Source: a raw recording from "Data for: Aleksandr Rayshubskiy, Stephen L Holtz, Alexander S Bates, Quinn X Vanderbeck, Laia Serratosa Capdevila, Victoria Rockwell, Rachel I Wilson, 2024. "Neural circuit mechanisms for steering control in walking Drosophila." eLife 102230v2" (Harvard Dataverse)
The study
The authors study neural circuits for steering in walking Drosophila. This part of the deposit holds 177 two-photon trials of the central complex from four experimental and four control flies. Labels suggest that pump puffs (presumably ATP) were meant to activate P-EN1 neurons through the channel P2X2.

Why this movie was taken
It is one control trial of the collection, not chosen for what it shows. Inferred from labels: GCaMP6f in E-PG compass neurons, and a P2X2 transgene without a P-EN1 driver, in a living fly tethered on a ball. Top: green is inferred GCaMP6f, magenta is the red detector (source unknown). Bottom: green dF/F of the same field, black-red-yellow-white for 0 to 1.9, relative to each pixel's 20th percentile. 250 frames, 0.2421 s each, 0 to 60.5 s. No puff is logged; whether and when puffs occurred is unknown. Each frame averages 3 volumes of 16 planes, so depths overlap. Smoothed, with no motion correction, so brain movement can alter dF/F; faint mottling may be noise. The neuropil is not named; scale and orientation are unknown. Walking is not shown.

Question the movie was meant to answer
In a control fly, where in the field does the green signal change over the minute, if at all, and how does any change develop over time?

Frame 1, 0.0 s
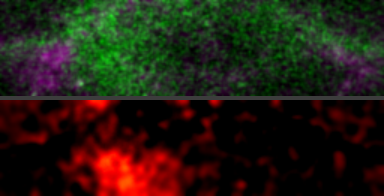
The E-PG neurons, the fly's compass cells, have raised calcium in one flank of the imaged neuropil, while most of the opposite flank sits near its own baseline. GCaMP6f brightens as calcium enters active neurons. Here it is broadly visible across an arching tissue, but dF/F is concentrated in one patch, roughly 0.6 to 0.9, with a smaller rise at the tissue's edge on the same side. The patch is probably the E-PG activity bump, though one frame cannot exclude brain displacement, and overlapping depths blur its borders.

In other work, E-PG neurons form a ring network in the ellipsoid body, where local excitation and broad inhibition sustain one bump whose position tracks heading. E-PGs also project to the protocerebral bridge, where activity appears on both sides. P-EN neurons receive this signal along with turning signals and feed it back shifted, moving the bump as the fly turns. Which neuropil this is remains uncertain.

In experimental flies, ATP would open P2X2 in P-EN1 cells and push the bump. This control apparently lacks the driver, so a puff should not excite P-EN1 directly. Bump movement here would more likely reflect the fly's own turning, visual input or internal drift.

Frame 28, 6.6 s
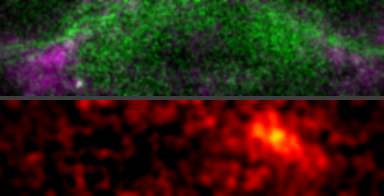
The E-PG population has moved its calcium peak from one flank of the arch to the other, as expected if the compass bump relocated. Activity first shifted up the original flank toward the crown, peaking at about 1.4 by 0.5 s, and faded to about 0.5 or less by 1.5 s. The same flank rebuilt to about 1.0 at 2.4 to 2.9 s and then stayed weak and diffuse, so the position was re-used before it was abandoned. By 6.6 s that flank is near baseline and the opposite flank holds a compact peak of about 1.1 to 1.2.

The switch took about half a second: a weak rise of roughly 0.8 still lay on the upper original flank at 6.1 s, and faint activity spanned the crown at 6.3 s. That suggests a fast passage over the crown, although the signal is too weak then to exclude a jump. The bright spot and red-channel tissue stay within about two pixels, so brain displacement is a poor explanation.

In other work, bump amplitude varies with the fly's turning speed [PMC5440168]. This fly may have paused and then turned, with P-EN neurons carrying the bump around.

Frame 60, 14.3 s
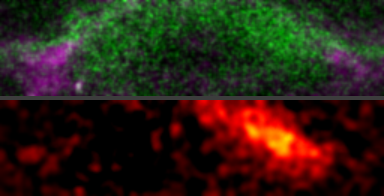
The E-PG bump left its flank through the lower part of the neuropil, lingered weakly low on the flank beside the small bright spot, and then returned to the flank it came from. It reached about 1.6 at 7.0 s, weakened, and by 8.5 to 9.2 s activity of about 0.9 extended down to the lower field edge near the midline. From 9.5 to 11.2 s only a faint rise of roughly 0.6 to 0.7 remained, now low on the bright-spot flank. At 11.7 to 11.9 s no bump stood out. By 12.6 s a peak of about 1.5 had returned, and after a dip near 13.9 s activity of about 1.2 stretches along the flank toward the crown at 14.3 s.

This orderly passage fits a closed ring seen obliquely, as in the ellipsoid body, with its lower arc dim and partly cropped. The bump probably swung around that arc as the fly turned, and then back, though the return route was not resolved. The red signal in the lower arc stays steady, so tissue displacement does not explain the passage. The weak phase may reflect lower E-PG firing, neurons outside the field, or both. With no puff record, the return cannot be tied to a stimulus.

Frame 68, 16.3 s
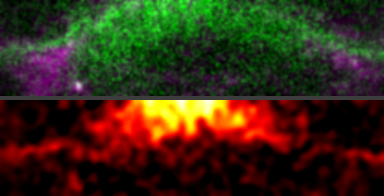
The E-PG population has shifted its calcium peak from the flank onto the crown of the arch, where it is now the strongest seen so far. The flank neurons still led at 14.6 s. By 15.1 s activity stretched up to the crown in two adjoining peaks, which suggests that neighbouring E-PGs were recruited along the arch rather than the bump simply jumping. The signal then sank to a broad rise of at most about 0.9 at 15.3 to 15.6 s, before crown neurons climbed steeply to about 1.8 by 16.3 s while the old flank peak faded.

A turn, relayed by P-ENs, could shift the bump this way, and faster turning might strengthen it, but neither is visible. The bump is cut off by the field edge, so its true peak may lie outside. Thin bands running outward from the neuropil on both sides brighten with the bump. They are probably neurites carrying the same calcium, perhaps E-PG axons bound for the gall, to which these cells project in other work [PMC5440168]. The red-channel tissue stays sharp and nearly still through the dip, so refocusing does not explain it.

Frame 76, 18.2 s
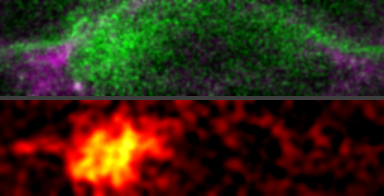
The E-PG population has carried its bump down from the crown into the flank beside the small bright spot, through neighbouring cells. Crown neurons reached the top of the dF/F scale (about 1.9) at 16.5 s, then the peak tightened and slid toward this flank by 17.0 s. By 17.5 s activity stretched down the arch, with a second, weaker patch ahead of the main peak. At 18.0 s it was dimmer and patchy along the upper flank, up to about 1.2, and by 18.2 s a compact peak of about 1.5 occupied the flank while the crown was near baseline.

This repeats the earlier order of stretching, dimming and re-forming. Probably new E-PGs were recruited as inhibition silenced the old ones, with the dip being a fast handover blurred by averaging within each frame; P-ENs could drive this during a turn. The red-channel tissue stays nearly in place and equally sharp, so neither lateral motion nor refocusing explains the shift or the dip.

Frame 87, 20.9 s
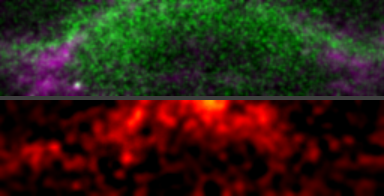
The E-PG bump first held its place and strengthened on the flank beside the small bright spot, then slid down that flank and vanished from it within about half a second. Flank neurons climbed from roughly 1.5 to the top of the scale (about 1.9) by 19.4 to 19.9 s while the opposite flank stayed low, as expected if recurrent excitation and broad inhibition sustained one heading. By 20.4 s the peak, still about 1.4 to 1.5, had moved toward the lower field edge. At 20.7 s only a diffuse rise of about 0.7 remained, and by 20.9 s the flank was near baseline while a broad, weak rise spanned the crown, reaching about 1 at the field edge.

The bump was therefore already moving when it faded, so this looks more like a fast relocation than a collapse in place, probably during a turn. It may have gone around the lower arc, but no signal was caught there in between, so the route is unresolved. A fast passage averaged within frames, plus GCaMP6f lag, would look broad and weak. The red-channel tissue keeps its sharpness and shifts by little more than a pixel, so refocusing is an unlikely cause.

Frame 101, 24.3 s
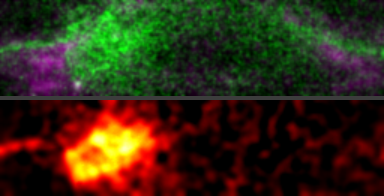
The E-PG bump appeared briefly on the crown and opposite flank, crossed back over the crown while weak, then rebuilt there and passed down into the flank beside the small bright spot. At 21.1 to 21.4 s activity of about 1.2 ran from the crown into the opposite flank; by 21.9 to 22.1 s weaker activity of about 0.8 to 1.0 lay on the bright-spot side. Crown neurons there then climbed from about 1.4 at 22.6 s to the top of the scale at 22.8 to 23.6 s, and fell back by 24.1 s. By 24.3 s flank neurons held a compact peak of about 1.6 to 1.7, with the crown near baseline.

The last step repeats the crown-to-flank handover of 16.5 to 18.2 s. Together with the downward exit at 20.4 s, the order of positions could be one complete circuit of the ring, although the link through the lower arc was not seen. A turn relayed by P-ENs probably moved the bump, and the weak phase may reflect fast movement averaged within frames. The red-channel tissue barely shifts, so displacement cannot explain the transfer. The thin bands outside the neuropil again brighten with the peaks, as neurites sharing the calcium signal would.

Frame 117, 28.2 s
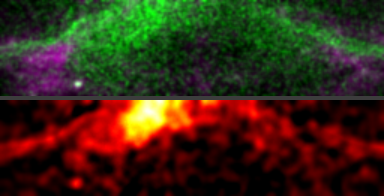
The E-PG bump dipped down the flank beside the small bright spot, rebuilt there and then moved back up toward the crown, reversing the last crown-to-flank shift. Flank neurons peaked at about 1.9 at 24.5 s and faded to a diffuse rise of about 0.7 to 0.8 at 25.5 s. By 26.2 s the remaining activity, up to about 1.2, lay low on the flank at the field edge, hinting that the bump was partly out of view. The flank recovered to about 1.7 by 26.7 s and stayed at the top of the scale to 27.5 s. By 28.2 s most of it was down to about 0.7, while neighbouring E-PGs near the crown held about 1.8.

In other work, P-ENs on the two sides of the bridge are excited by opposite turns and shift the bump in opposite directions [PMC5440168], so the fly probably turned one way, then back. This control's bump can therefore reverse without a known puff. The bright spot and red-channel tissue stay put. The neurite bands outside the neuropil dim and brighten with the flank neurons, so they need no movement to explain them.

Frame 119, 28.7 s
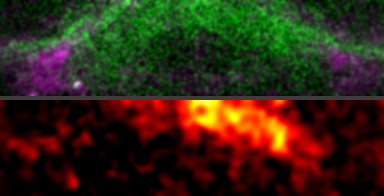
The E-PG population has swept its bump over the crown into the flank opposite the small bright spot, continuing the direction begun at 27.5 s. At 28.4 s activity of roughly 1.0 to 1.6 bridged the whole crown, and by 28.7 s it ran from the crown down the opposite flank, with uneven peaks of about 1.4 to 1.6. The neurons that led at 28.2 s had fallen to about 0.7 or less, and the flank beside the bright spot was near baseline.

This continuous bridge favours neighbour-to-neighbour recruitment over a jump, at least here. The broad, lower profile probably blends a fast-moving bump, averaged within each frame, with GCaMP6f decaying behind it. A fast turn relayed by P-ENs is the likely drive, though walking is unseen. The red-channel tissue shifts by less than a pixel between these frames, so movement does not explain the transfer, and the neurite bands outside the neuropil fade as the bright-spot flank falls silent.

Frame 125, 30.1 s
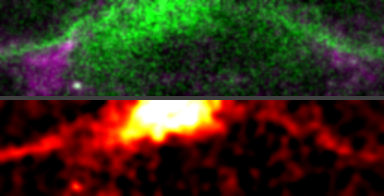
The E-PG bump reversed again: it peaked on the flank opposite the small bright spot, returned to the crown and began moving toward the bright-spot side. Flank neurons reached about 1.5 to 1.8 at 28.9 s, then weakened until a patchy rise of roughly 0.8 to 1.4 stretched from flank to crown at 29.4 s. Crown neurons then climbed to the top of the scale by 29.6 s while the flank lagged at about 0.7 to 0.9 before nearing baseline by 30.1 s, when the saturated peak had shifted toward the bright-spot side.

The overlap supports handover between neighbours, with the lingering flank signal probably partly GCaMP6f decay. As at 16 and 23 s, dimming preceded a steep crown surge, so reversing and strengthening may go together, perhaps through a turn the other way with faster walking. The neurite bands outside the neuropil brighten on both sides as the crown surges, consistent with a real rise in calcium, and the red-channel tissue stays nearly in place.

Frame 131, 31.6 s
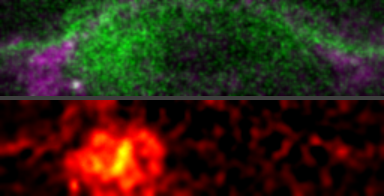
The E-PG bump completed its reversal, leaving the crown for the flank beside the small bright spot, then dimmed there before re-forming. Crown neurons stayed at the top of the scale through 30.4 s, fell to about 1.6 at 30.6 s and neared baseline by 30.9 s, when flank neurons held a diffuse rise peaking near 1.2. Flank activity sank to at most about 0.9 at 31.1 s, then rebuilt to a peak of about 1.4 by 31.6 s.

This is the third crown-to-flank handover of this kind, after those near 16.5 and 23.1 s. The fly may be repeating a turn, although three events cannot establish a rhythm. The dip came after the crown had emptied, so recurrent excitation was probably still weak at the new position. The opposite flank stayed low, as broad inhibition would predict. The red-channel tissue blurs in the single frame at 30.6 s, which may exaggerate the first part of the crown's fall, but it is sharp again at 30.9 s, when the crown has emptied and the flank is active.

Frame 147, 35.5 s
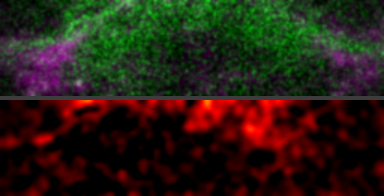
The E-PG bump collapsed on the flank beside the small bright spot, rebuilt at nearly the same place for about two seconds, then gave way to weak activity across the crown. Flank neurons fell from about 1.3 to 0.5 or less by 32.3 s, when a faint rise of about 0.6 appeared at the crown. They recovered to about 0.8 by 32.8 s and 1.4 by 33.5 s, while the opposite flank stayed low. The signal then eased to about 1.0 by 34.7 s and neared baseline by 35.5 s, leaving patches of roughly 0.6 to 0.9 at the crown and upper opposite flank.

Rebuilding in place suggests that a heading can survive a dip in activity, through residual recurrent excitation or a visual cue, although a brief excursion and return is also possible. The final shift probably begins another handover. At 35.5 s the bright spot dims and the red-channel tissue blurs, so movement or refocusing may deepen the loss, but would less easily explain the rise elsewhere.

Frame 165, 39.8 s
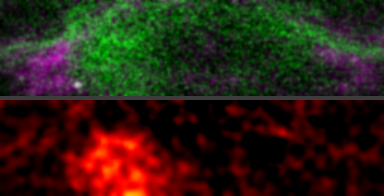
The E-PG bump finished its shift to the flank opposite the small bright spot, slipped weakly through the lower arc, reappeared over the crown and opposite flank, and then crossed into the bright-spot flank. Opposite-flank neurons peaked at about 1.7 to 1.8 by 35.7 to 35.9 s and had fallen to about 0.6 by 36.4 s. From 36.4 to 36.9 s faint patches of about 0.5 to 0.6 lay along the lower edge near the midline and low on the bright-spot flank. By 37.4 to 37.7 s activity of about 0.9 again spanned the crown and opposite flank. The peak reached the crown at about 1.5 by 38.2 to 38.4 s, leaned toward the bright-spot side by 39.1 s, and occupied that flank at roughly 0.9 to 1.2 by 39.8 s, strongest at the lower edge.

The lower patches repeat the passage near 9 s, so the 36.9 s minimum was probably a fast excursion through the dim lower arc rather than E-PG activity simply collapsing, although the way back to the crown was not resolved. The later ordered transfer suggests recruitment between neighbours, probably P-EN-driven during a turn. The bright spot dims at 36.7 s, so refocusing may deepen the minimum, but the lower arc rises then while red signal there stays steady. This fourth crown-to-flank handover follows the last by about eight seconds, still weak evidence for a rhythm.

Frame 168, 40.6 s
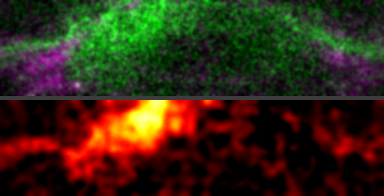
The E-PG bump strengthened abruptly on the flank beside the small bright spot, then reversed and climbed back toward the crown. The peak moved from the lower field edge to mid-flank while jumping from roughly 0.9 to 1.2 to about 1.7 by 40.1 s, a one-frame rise that GCaMP6f can follow if firing increases sharply or strongly labelled neurons take over. By 40.3 s activity of about 1.4 to 1.6 formed a continuous band up to the crown, and by 40.6 s the peak, about 1.7, sat at the upper flank and crown while the lower flank fell to about 0.7. The opposite flank stayed low.

The order resembles 26.2 to 28.2 s, when weak activity low on this flank also surged and then moved upward. Part of each surge may be the bump coming back into view from the cropped lower arc. The fly may also have resumed faster walking and turned the other way, with P-ENs recruiting neighbouring E-PGs, though the fall lower down partly reflects calcium decay. The neurite band beside this flank brightens with it, and the red-channel tissue moves by less than a pixel, so movement is an unlikely source of the surge.

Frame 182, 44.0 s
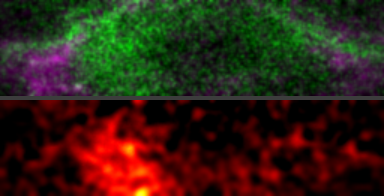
The E-PG bump abandoned its brief climb toward the crown, held its place on the flank beside the small bright spot while dimming, then moved down that flank. By 41.1 s the peak, about 1.4 to 1.5, was back on the flank. Activity there sank to roughly 0.7 to 0.8 by 42.8 s and recovered to about 1.0 to 1.2 by 43.5 s. At 44.0 s the upper flank was weaker and the strongest signal, about 1.5, lay at the lower field edge, so the true peak may be out of view.

Unlike the near-loss at 32.3 s, this dip never emptied the position, which better supports a heading being held at low amplitude through residual recurrent excitation, perhaps during slow walking or a pause. The late shift probably reflects a renewed turn recruiting neighbouring E-PGs. The bright spot softens at 44.0 s and the tissue moves by little more than a pixel, so slight movement may affect amplitude there, but it is too small to relocate the peak. The neurite band fades as the upper flank does, as it would if it shares these cells' calcium.

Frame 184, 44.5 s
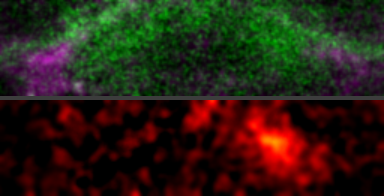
The E-PG bump switched from the flank beside the small bright spot to the opposite flank in about half a second, apparently around the lower arc, since no bridge formed over the crown. At 44.2 s the old flank had collapsed to a remnant of roughly 0.9 at the lower edge, displaced toward the midline, while opposite-flank neurons had risen to about 0.7 and the crown stayed near baseline. By 44.5 s they held a compact peak of about 1.1 to 1.2, with a weaker crown patch.

The peak had already moved down the old flank at 44.0 s, and a faint rise spans the lower midline at 44.0 to 44.2 s. The order therefore fits a fast passage through the dim lower part of a ring, about half a turn in two frames, as during a rapid turn relayed by P-ENs. Overlap of the two positions may come from averaging within each frame and from GCaMP6f decay. The lower signal is close to noise, so a jump, with inhibition silencing the old bump as a new one grew, cannot be excluded. The bright spot and red-channel tissue move by about a pixel, so displacement cannot explain the switch.

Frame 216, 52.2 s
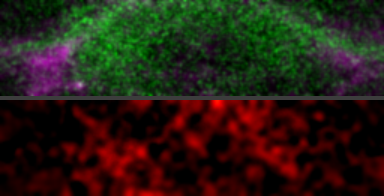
The E-PG bump settled on the flank opposite the small bright spot and the adjoining crown for about three seconds, then came and went, returning twice before losing its focus. Flank neurons rose to about 1.7 by 45.4 s and stayed near 1.3 to 1.6 to 47.1 s, with activity of about 1.0 to 1.3 stretching to the crown. At 47.6 to 47.9 s they fell to about 0.5 or less while a weak rise of about 0.6 lay on the bright-spot flank. The bump was back at about 1.1 to 1.2 by 48.4 to 48.9 s, then weakened, with about 0.9 left at the crown by 49.6 s. From 50.1 to 51.2 s at most a faint rise remained, mainly on the bright-spot flank. Crown neurons then surged to about 1.3 to 1.5 at 51.8 to 52.0 s, with opposite-flank neurons at about 1.2, and by 52.2 s only weak activity was scattered over both flanks and the crown.

The stable phase fits recurrent excitation holding one heading. The later losses each took one or two frames, so they look like brief excursions or collapses rather than one slow decline in firing, perhaps as the fly turned back and forth with pauses between. The bright spot and red-channel tissue stay nearly in place, making displacement an unlikely cause.

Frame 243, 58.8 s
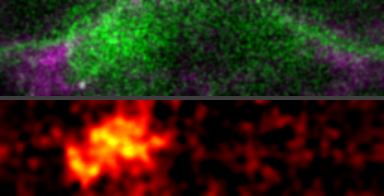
The E-PG population rebuilt a focused bump on the flank beside the small bright spot, then sent it over the crown, down the opposite flank and through the lower arc back to where it began. Flank neurons rose from about 0.6 at 53.5 s to roughly 1.0 to 1.2 by 55.4 s, slowly for GCaMP6f, so firing probably built up gradually through recurrent excitation. After a low spread over the whole arch at 56.1 s, activity of about 1.0 to 1.4 joined the crown and opposite flank at 56.4 to 56.9 s. It then sank toward the lower edge, with patches of about 0.6 to 0.8 near the lower midline at 57.3 s. By 57.8 s the bright-spot flank held about 0.9; it dimmed again at 58.1 to 58.3 s and reached about 1.4 by 58.8 s, with the opposite flank low.

The positions follow each other in one direction around the neuropil, so the fly may have turned through a full circle, with P-ENs passing activity between neighbours, rather than turning and returning. The first step, from low on the bright-spot flank at 55.9 s to the crown, was not resolved. The bright spot drifts by about four pixels near 57 to 58 s while most red-channel tissue moves by about one, far too little to move the bump between flanks.

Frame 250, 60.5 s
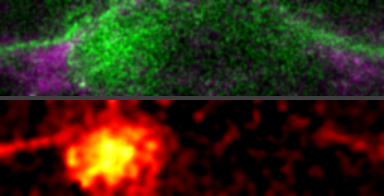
The E-PG bump stayed on the flank beside the small bright spot, strengthening in bursts and settling slightly lower while the opposite flank stayed low. Flank neurons rose to about 1.8 by 59.3 s. At 59.8 s activity of about 1.3 leaned up toward the crown, but it drew back by 60.0 s and formed a compact peak of about 1.6 to 1.7 at 60.3 to 60.5 s. One position dominating throughout fits recurrent excitation and broad inhibition holding one heading, with the lean perhaps a small turn and correction. The neurite bands outside the neuropil brighten on both sides with these bursts, consistent with real rises in calcium.

Over the minute, this control's bump held, dimmed, reversed, and travelled over the crown and through the dim lower arc. Such changes do not require P-EN1 activation through P2X2, so they set a background against which puff-driven shifts would have to be judged. Without walking or puff records, their cause remains open.

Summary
In other work, E-PG neurons encode heading as one calcium bump, sustained by local excitation and broad inhibition and shifted by P-ENs during turns [PMC5440168]. Here, GCaMP6f probably reports that bump around an obliquely seen ring, with a bright arch and a dim, partly cropped lower arc.

E-PG activity began on the bright-spot flank (0.0 s), occupied the opposite flank by 6.6 s, passed through the lower arc (8.5 to 9.2 s) to linger weakly low on the bright-spot flank, and was back on the opposite flank by 12.6 s. It crossed the crown to the bright-spot flank by 18.2 s, slid down it at 20.4 s and reappeared over the crown and opposite flank at 21.1 s. Between 22.6 and 31.6 s it came down the bright-spot flank, swept to the opposite one and returned. It rebuilt in place by 33.5 s, made another excursion (35.5 to 39.8 s), and switched to the opposite flank at 44.2 to 44.5 s. It held there to 47.3 s, then came and went, with a last crown surge at 52.0 s. It re-formed on the bright-spot flank by 55.4 s, passed over the crown, opposite flank and lower arc (56.4 to 57.8 s), and ended on the bright-spot flank (60.5 s). Turning probably drove these shifts, but walking is unseen.

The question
The movie answers this mostly. E-PG signal changes around the whole visible ring: both flanks, the crown and, weakly, the lower arc take turns being active. Change develops as holding, dimming, re-forming and movement in both directions, not one trend. The bright-spot flank (0.0, 44.0, 60.5 s) and crown (30.1 s) show clear peaks; 20.9 s shows a weak, spread state. Frames at 28.2 to 28.7 s best show continuous travel over the crown, and 8.5 to 9.2 s best show the lower arc.

The redistribution is clear because red-channel tissue stays within about two pixels and aligning the frames to it leaves the changes intact. Another control trial of this fly shows similar travel around the ring. Amplitudes are less certain, given saturation, cropping and overlapping depths. With no puff or walking record, neither the cause nor the absence of a puff effect can be established.

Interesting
1. Thin bands running outward on both sides brighten with the neuropil signal, chiefly when the bright-spot flank is active, and not with tissue displacement. They are probably neurites, perhaps E-PG axons to the gall. Confidence is moderate that the change is calcium, low on their identity and on why one flank dominates. Test by tracing single labelled E-PGs and imaging the galls.

2. The bump rebuilt near its former position after a near-loss (32.3 to 33.5 s), and kept its place through a shallower dip (42.8 to 43.5 s). Residual recurrent activity or a visual cue might preserve heading. Confidence is moderate for the shallow dip, lower for the near-loss, where an excursion is possible. Test in darkness with faster imaging of the whole ring.

3. Several apparent losses or switches (8.5 to 11.2, 36.4 to 36.9, 44.0 to 44.5, 56.4 to 57.8 s) look like passage through the dim lower arc, so the compass may mostly slide rather than jump or collapse. Confidence is moderate to high near 9 s and moderate near 57 s, lower for 36 and 44 s. Test with full-ring imaging while rotating or abruptly displacing a visual cue.

